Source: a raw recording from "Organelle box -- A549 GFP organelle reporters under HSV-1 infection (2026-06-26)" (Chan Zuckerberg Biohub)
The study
Live A549 human lung adenocarcinoma cells, each well carrying one GFP-tagged marker (six in all), are left uninfected or infected with mCherry-tagged herpes simplex virus 1 (HSV-1) at MOI 3 and imaged by spinning-disk confocal.

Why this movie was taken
It is one of 32 infected fields (wells B5, C5) with the G3BP1 marker; 9 uninfected fields (well A5) are the control. The field was not chosen for what it shows and may be uneventful. Panels, same field: top left, GFP-tagged G3BP1 (stress granule marker), maximum projection that may not span the cells' whole depth; top right, label-free phase reconstructed from brightfield, one plane; bottom left, viral mCherry, which fills infected cells, one plane; bottom right, Hoechst (DNA), one plane. Seven frames, at 0, 3, 6, 9, 12, 15 and 18 h after virus was added; cells can move, divide or detach unseen between frames. 0.352 µm per pixel. Fixed contrast, gamma 0.7; the brightest parts can saturate. No correction for bleaching, drift or focus. Fields of one well may overlap.

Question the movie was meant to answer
Do the G3BP1 signal, viral mCherry, DNA stain and cell shape change over 18 h after virus addition, and if so when and in which cells?

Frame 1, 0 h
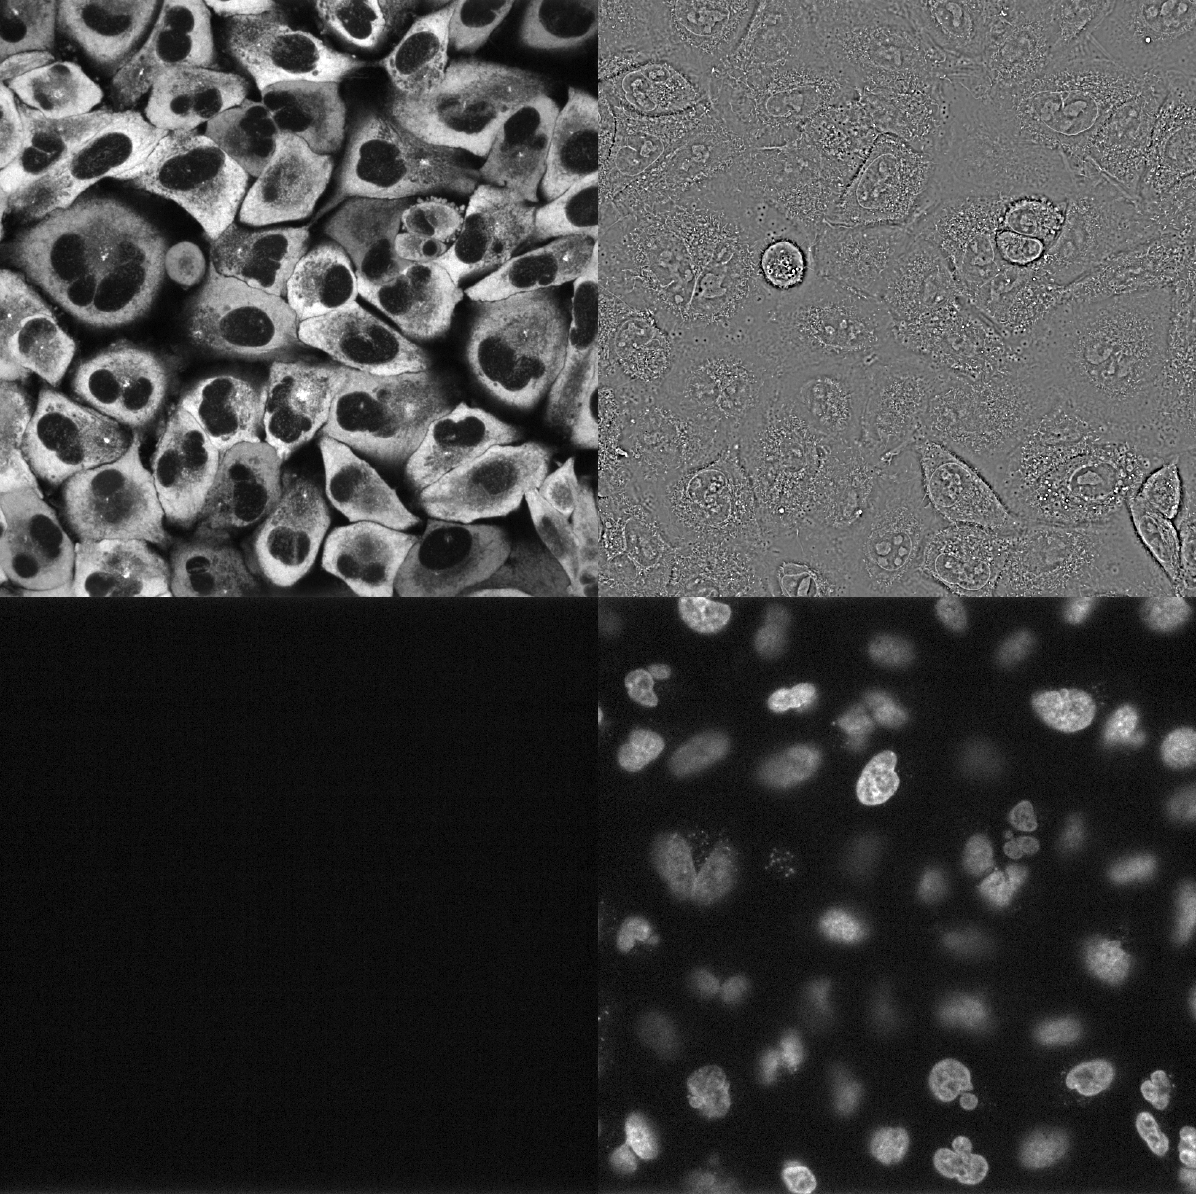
These A549 lung epithelial cells are at rest with respect to stress: G3BP1 is spread through the cytoplasm and shut out of the nuclei, as expected while ribosomes are busy translating. G3BP1 binds RNA, and when translation initiation stalls, for instance after the double-stranded RNA sensor PKR phosphorylates eIF2α, it condenses with stranded mRNAs into stress granules. Many cells do hold one or a few bright specks beside the nucleus, often in its notch, but these are too few and too localised to look like a typical stress granule response. They may be small G3BP1 aggregates or autofluorescent vesicles.

HSV-1 delivers its genome to the nucleus, where it is transcribed and copied. In other work its proteins, including ICP34.5, Us11 and the RNase vhs, blunt PKR signalling or stress granule assembly, so the experiment asks whether granules form at all as infection proceeds. No cell shows viral mCherry yet, consistent with virus only just added.

The monolayer is mostly flat and attached. Many nuclei are lobed or multiple, so this irregularity precedes any viral effect; uneven Hoechst partly reflects nuclei lying outside the single plane. A few rounded cells, including a blebbed one with fragmented nuclei, were probably already dying or loosely attached.

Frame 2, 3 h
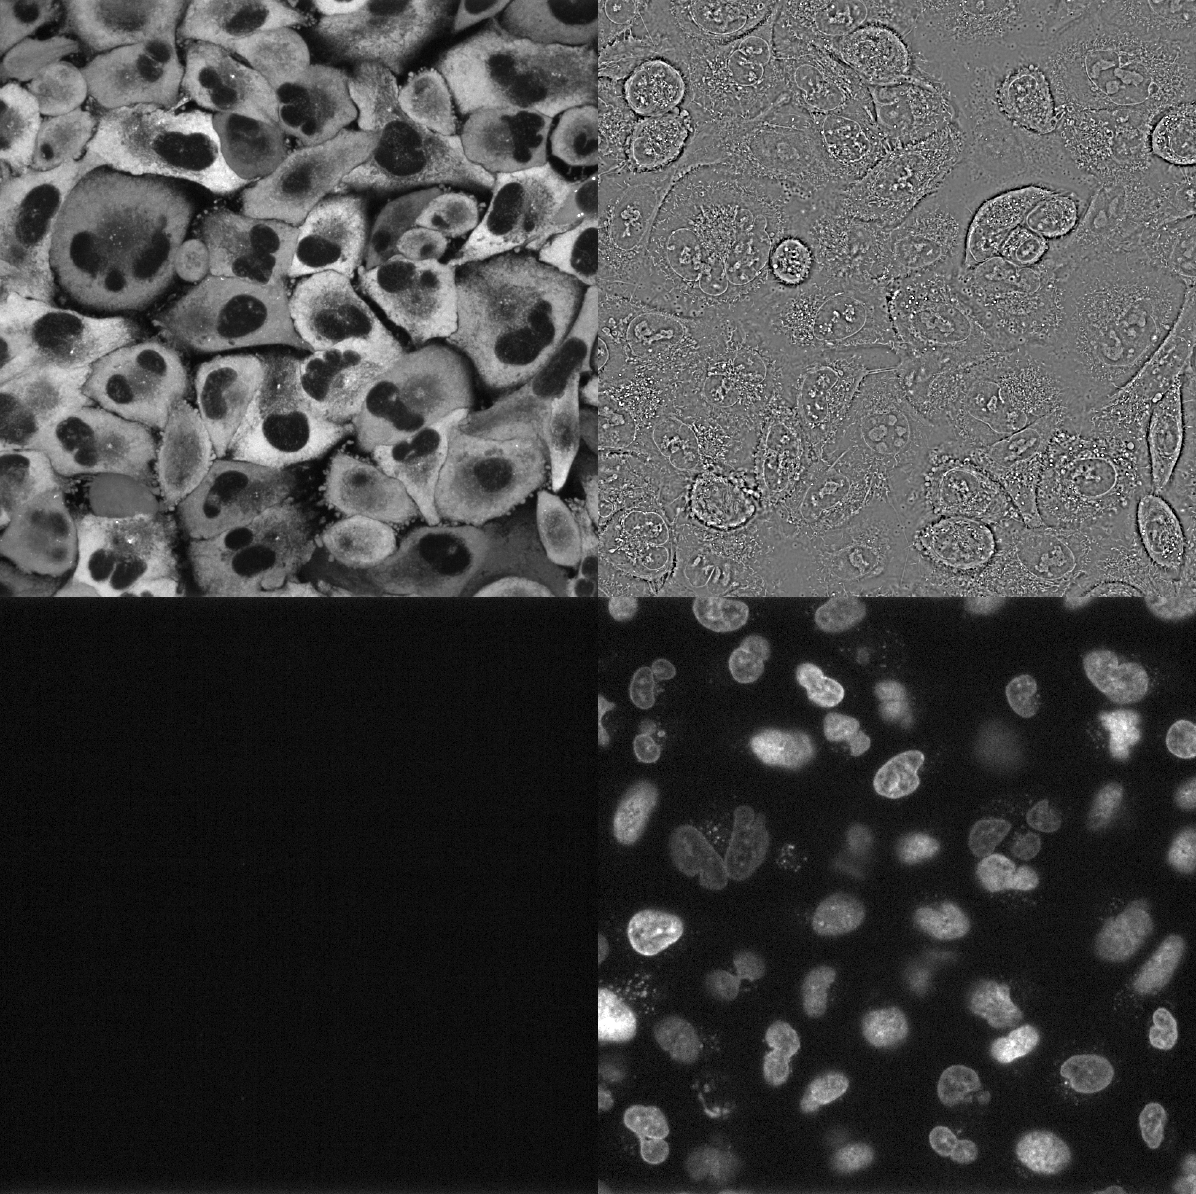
By 3 h these cells still make no detectable viral mCherry, though entry and immediate-early transcription could already be under way, since reporter protein must accumulate and mature before it shows. G3BP1 remains diffuse in the cytoplasm, so there is no sign of a broad translation arrest. The perinuclear specks have not spread or multiplied: the brightest one in the giant multinucleate cell has faded to a few faint points, unlike a building stress granule response.

The cells' shape changes more. Several have pulled in and thickened, with strong phase outlines and small beads along their edges, probably blebs or retraction remnants. Uninfected cells filmed in parallel stay flat over the same interval, so this is probably an early response to virus or its inoculum rather than ordinary migration, though the uninfected cells come from one sparser well. One low-G3BP1 cell shows no nuclear shadow, and irregular DNA clumps lie at its position, suggesting mitosis or a dying cell.

The blebbed cell I called probably dying persists with smoother margins, so that reading is weakened.

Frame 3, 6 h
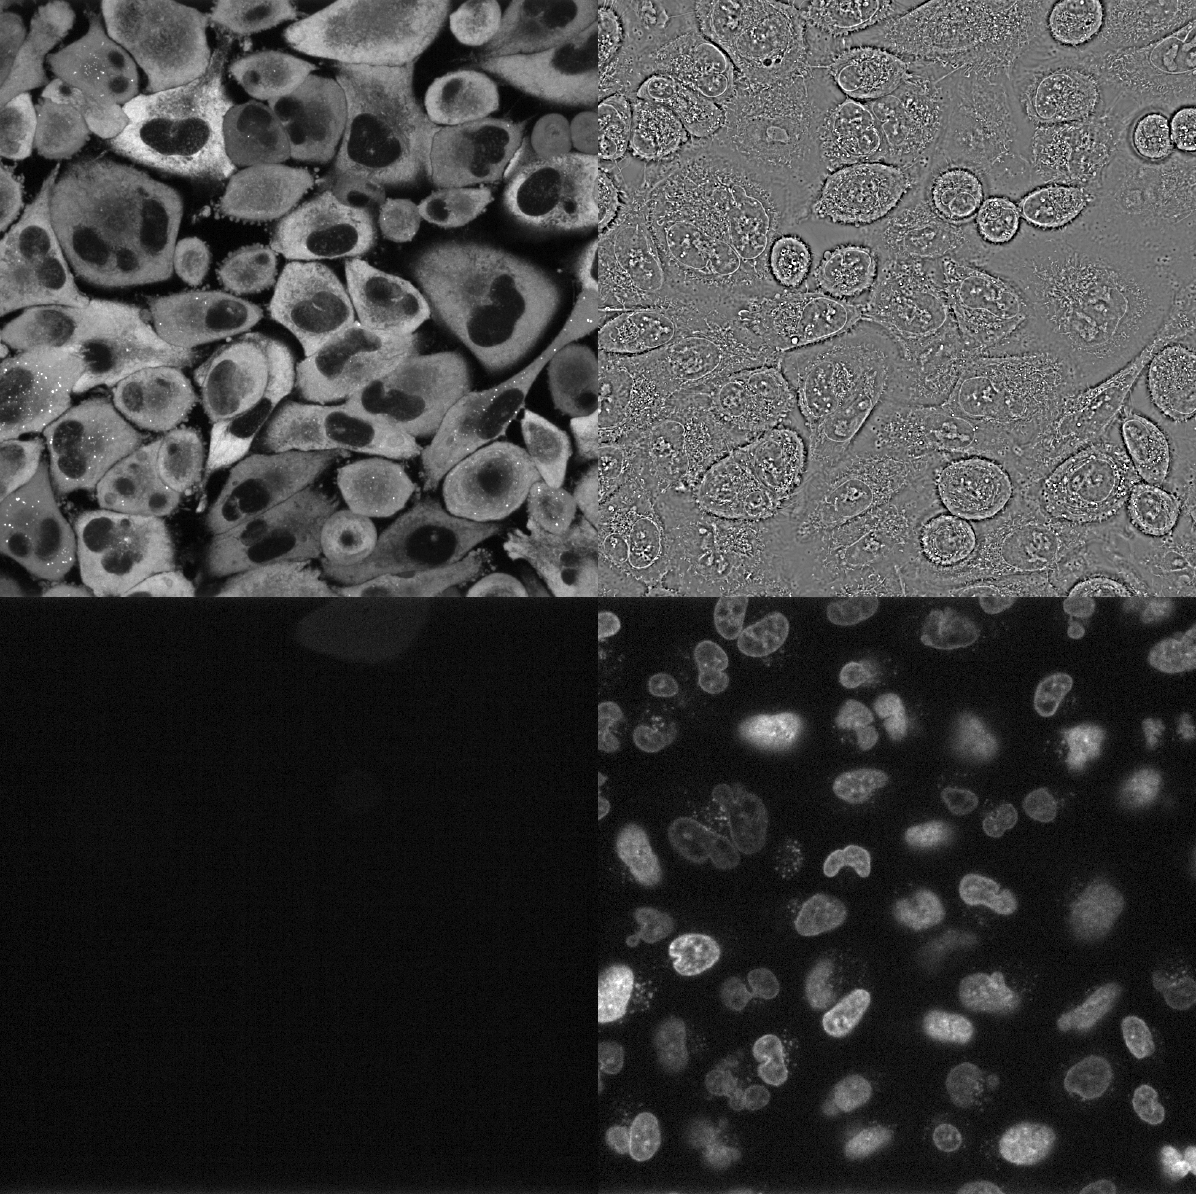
A subset of cells now condenses G3BP1 into many small, separate granules scattered through the cytoplasm, clearest in a cluster at the left edge and in a spindly cell on the right. This differs from the earlier perinuclear specks and looks like stress granule assembly, probably from stalled translation initiation, perhaps through PKR sensing viral RNA. The granules are small, mostly under a micrometre, so RNase L-dependent bodies, which also hold G3BP1 and form in A549 cells given double-stranded RNA (PMC7008361), are an alternative. Most of each granular cell's G3BP1 stays diffuse, and most cells have no granules, so the response is partial and uneven.

Viral gene expression is just becoming detectable: one broad, flat cell and, more faintly, one rounded low-G3BP1 cell carry mCherry. The broad cell shows no obvious granules, while the granular cells have no visible mCherry. That would fit viral suppression of granules where expression is strongest, but two cells cannot establish it, and granular cells may be infected below detection.

More cells contract and round up, opening gaps in the monolayer. Uninfected cells filmed in parallel instead keep spreading into free space, so this contraction probably reflects infection even though it precedes detectable reporter in most cells. Most nuclei remain intact, but the broad expresser's already looks dim inside a faint rim.

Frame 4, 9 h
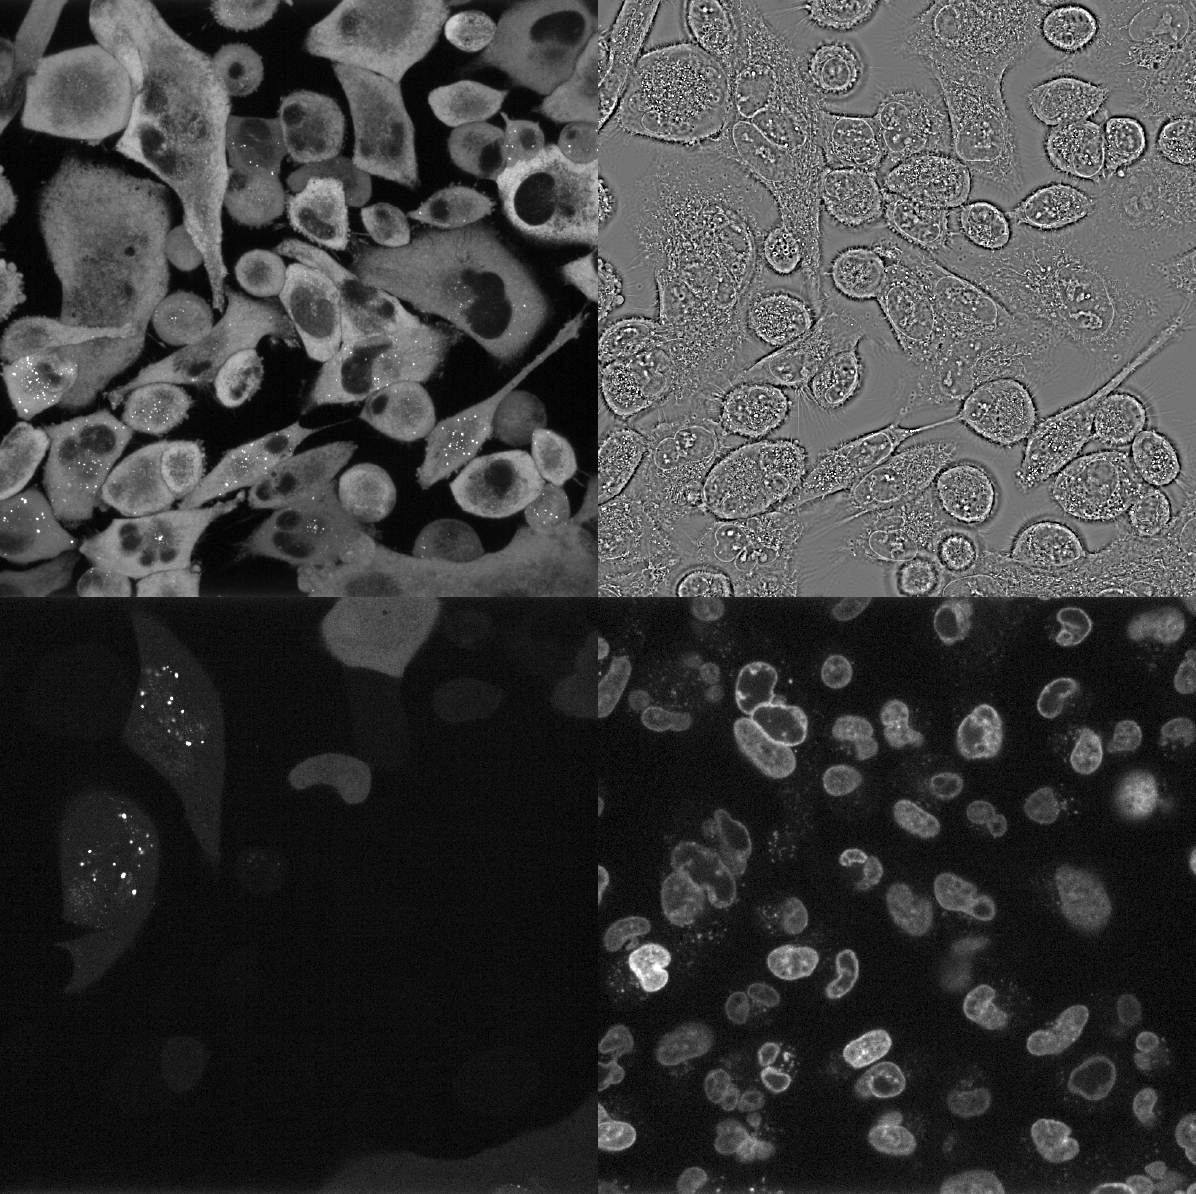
Viral gene expression now advances in several cells, and stress granules build mainly in others. mCherry brightens in the broad cell seen at 6 h and appears in the giant multinucleate cell, an elongated multinucleate neighbour and a broad cell at the bottom edge. Several of their nuclei have hollowed, with Hoechst pushed to the rim, as when HSV-1 replication compartments displace host chromatin in other work.

The strongest expressers keep G3BP1 mostly diffuse. In the giant cell its nuclear exclusion has become weak, perhaps from leakage or from cytoplasm overlying the nuclei. Two mCherry-positive cells also contain bright mCherry dots with no matching G3BP1 granules, so these are probably reporter aggregates or vesicles.

Meanwhile more cells hold G3BP1 granules, and they are larger and brighter in the spindly and left-edge cells, which lack clear mCherry and mostly retain solid nuclei. This strengthens the inverse relationship and fits viral suppression of granules, or a response that restrains infection. Contraction has opened wider gaps, still beyond visibly infected cells.

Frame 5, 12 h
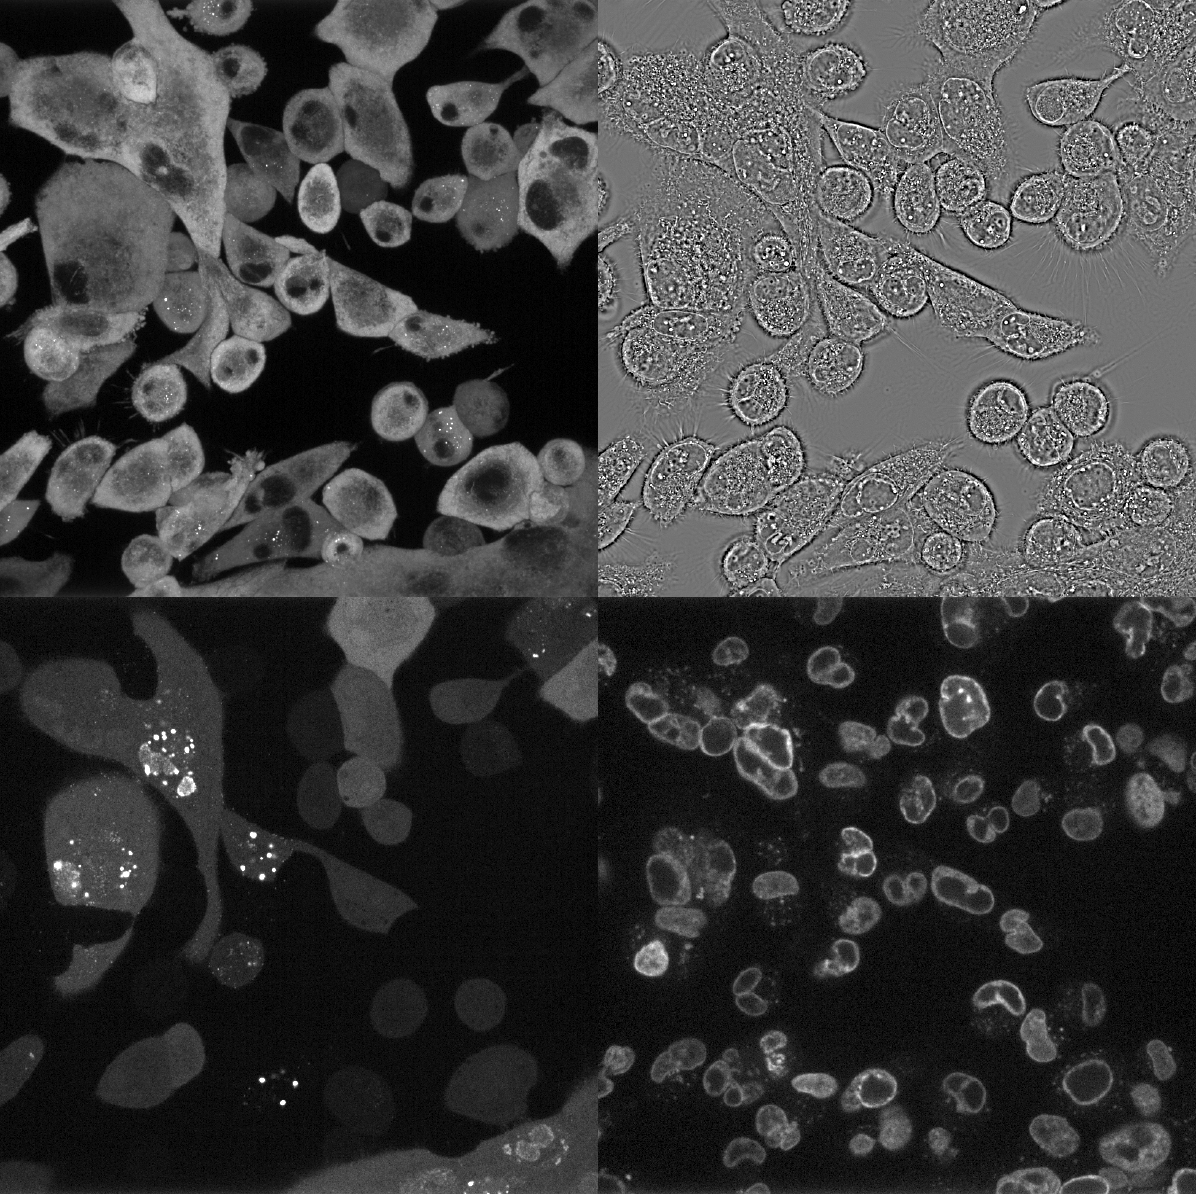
Viral gene expression spreads to more cells as stress granules decline. Diffuse mCherry brightens in the broad expressers and appears, mostly faintly, in many others, now covering about 60% of cell area. Hollow Hoechst profiles with a bright rim now make up over half of the measurable nuclei, consistent with expanding replication compartments.

The elongated multinucleate cell now looks continuous with its broad left neighbour. At 9 h a sharp border and an mCherry step separated them; now neither is visible and their mCherry is nearly equal, as if cytoplasm has mixed through virus-induced fusion. Close overlap remains possible.

The bright mCherry dots now cluster with ring-like or mottled structures over several nuclei, notably in this cell and the giant multinucleate one, which weakens my vesicle reading: they may be viral protein assemblies in or around nuclei. One cell has dots around a hollow nucleus with little diffuse signal. G3BP1 is again low over one giant-cell nucleus, so leakage looks unlikely.

Granules have dimmed in the left-edge cell and are fewer overall, so these condensates are probably dissolving as translation recovers or viral antagonists accumulate. A rounded cell, probably the former spindly one, keeps granules without clear mCherry between two faintly positive, granule-free neighbours, fitting the inverse relationship. Continued retraction, and perhaps detachment, leaves a wider bare area crossed by thin retraction fibres.

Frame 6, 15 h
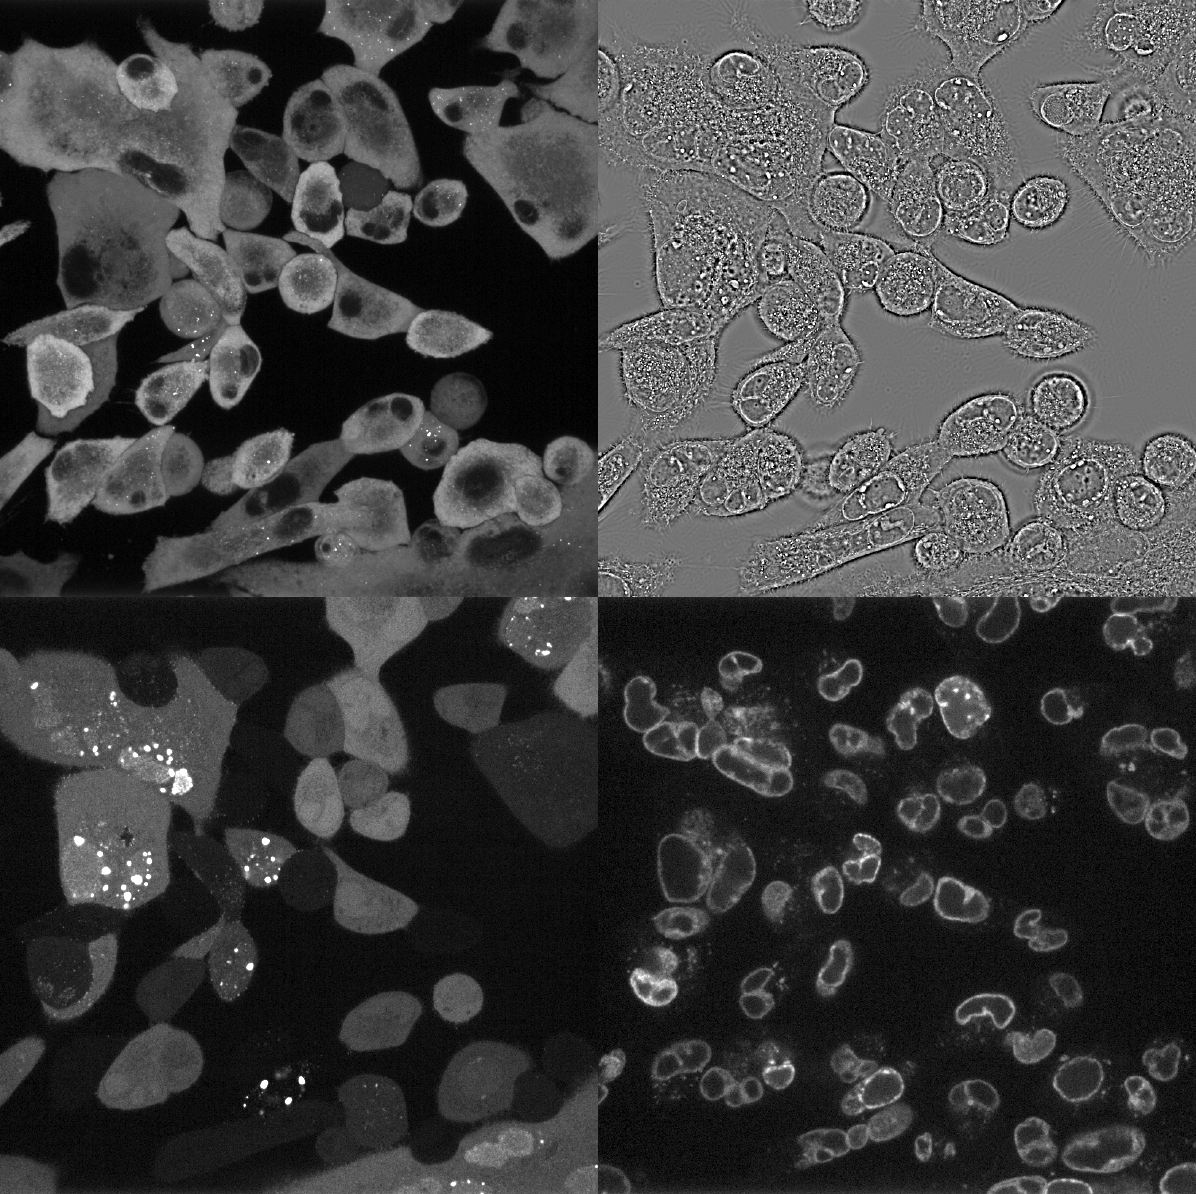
Viral gene expression now reaches most cells: mCherry brightens in those faintly positive at 12 h and becomes detectable in several that lacked it, whether from slower primary infections or secondary spread. Rimmed, hollow nuclei are commoner too, and both large nuclei of the giant cell are strikingly emptied of Hoechst, fitting expanding replication compartments.

Most cells keep G3BP1 diffuse, and the tapered cell at the edge of the bare area has lost its granules, consistent with continued disassembly. The rounded holdout retains granules without clear mCherry between brightening neighbours, but a few positive cells also hold bright specks, including the broad expresser, so the inverse relationship is only a tendency.

A few spiky, rounded cells flatten and lose their fibres, but the cells together cover no more ground than at 12 h, so contraction has halted rather than reversed. The elongated multinucleate cell withdraws its tail into the mass it now shares with its neighbour. The broad expresser and the cell below it, clearly different in mCherry at 12 h, are now almost equally bright across a connecting neck. Fusion could explain this, but the lower cell's own expression catching up would look the same.

